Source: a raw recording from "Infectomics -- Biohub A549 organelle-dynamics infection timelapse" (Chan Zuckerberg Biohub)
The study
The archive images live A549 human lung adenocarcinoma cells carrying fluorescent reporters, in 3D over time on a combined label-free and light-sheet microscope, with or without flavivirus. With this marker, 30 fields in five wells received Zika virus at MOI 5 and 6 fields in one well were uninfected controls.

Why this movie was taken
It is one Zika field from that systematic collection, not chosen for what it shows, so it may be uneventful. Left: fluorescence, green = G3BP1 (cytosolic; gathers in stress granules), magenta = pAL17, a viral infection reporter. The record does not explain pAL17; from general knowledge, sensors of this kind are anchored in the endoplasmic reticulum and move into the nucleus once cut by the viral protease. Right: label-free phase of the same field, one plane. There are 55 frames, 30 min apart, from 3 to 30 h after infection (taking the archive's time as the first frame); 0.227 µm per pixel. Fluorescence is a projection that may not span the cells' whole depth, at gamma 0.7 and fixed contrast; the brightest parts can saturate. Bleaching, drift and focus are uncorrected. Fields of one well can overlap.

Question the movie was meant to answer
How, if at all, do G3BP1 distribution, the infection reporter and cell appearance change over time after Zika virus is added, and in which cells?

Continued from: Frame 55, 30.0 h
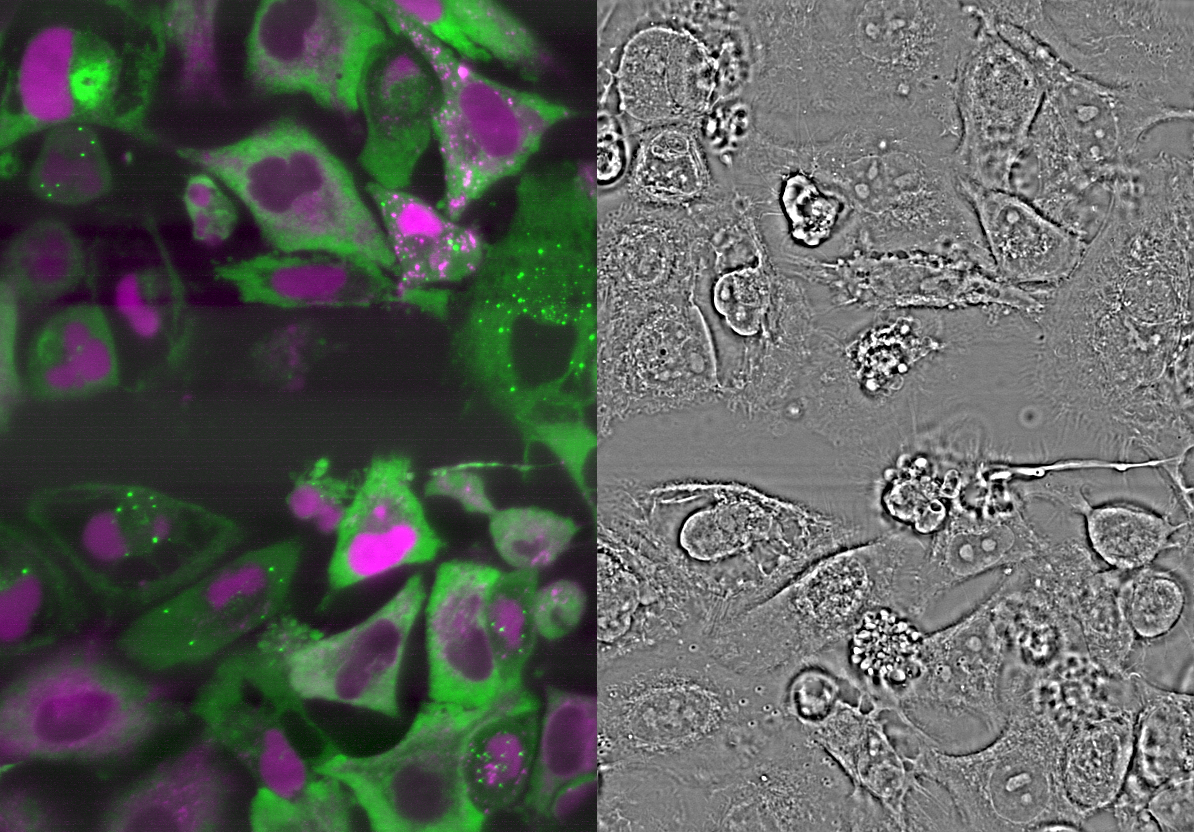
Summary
Zika remodels ER membranes for replication, while G3BP1 can condense around stalled or fragmented RNA when host cells sense infection. Through 9.5 h, these A549 cells spread, closed a gap and divided, with G3BP1 diffuse; nuclear pAL17 began rising in a few undivided cells between 5 and 6.5 h. Mitotic cells lost nuclear pAL17 and their daughters quickly regained it, suggesting a soluble, nuclear-targeted pool independent of new cleavage. From 10 h, G3BP1 formed scattered granules (stress granules or RNase L-dependent bodies) or juxtanuclear patches, probably near replication membranes. Granules and patches appeared asynchronously, in either order, and interconverted; one cell made two granule waves. From about 14 h cells vacuolated, sometimes reversibly, and from 15 h some collapsed into blebbing balls, probably by apoptosis; deaths became frequent from 19 to 24 h. By 30 h survivors ranged from diffuse to granular to patch-bearing, and cells with dim nuclei still divided. Infection, G3BP1 condensation and death are probably linked, but only loosely within single cells.

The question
Largely answered for the population, less so for single cells. G3BP1 clearly changes from diffuse (3.0, 9.5 h) to granules or patches in many, but not all, cells (15.0, 22.0, 30.0 h); bright G3BP1 foci in the field rise about fivefold by 18.5 h, while three uninfected fields, all from one well, show no sustained rise. Nuclear pAL17 rises in several cells; the undivided left-hand neighbour gains about fourfold from 4 to 15 h. Yet it stayed granule-free until death by 24.0 h, whereas the large pAL17-poor cell formed a patch and granules around a dark nucleus. Cell appearance changes through vacuolation and blebbing death, largely absent from the uninfected fields; lobed nuclei occur there too and are not diagnostic. A second Zika well shows the same kinds of change. So Zika probably causes them, but without viral staining the movie cannot prove which cells were infected.

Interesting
1. G3BP1 patches, sometimes ring-like, sit in nuclear notches (18.5, 22.0, 30.0 h). They resemble the doughnut-shaped Zika replication compartment, which gathers near the centrosome and dents the nucleus in other cells [PMC8699624], and G3BP1 associates with Zika replication complexes [PMC6613768]. I favour that identity, but granules gathered at the centrosome could look alike. Staining for double-stranded RNA, NS3, ER and pericentrin would separate these.

2. Giant vacuoles can resolve: two cells lost theirs by 18.5 h, and one clustered cell's collapsed by 21.5 h before reopening. Vacuolation may be a survivable osmotic or membrane-trafficking disturbance rather than committed paraptosis. Reversibility is well supported, mechanism is not. ER, endosome and plasma-membrane markers with faster imaging could distinguish resorption from emptying.

3. Two pAL17-poor cells condensed G3BP1 with dark nuclei; one died by 15.0 h, the other survived to 30.0 h. They are probably infected cells lacking enough reporter, since pAL17-poor cells in uninfected fields stay diffuse, but a response to infected neighbours is possible. Fixing the same cells for viral RNA and NS3, alongside mock controls, would test this.

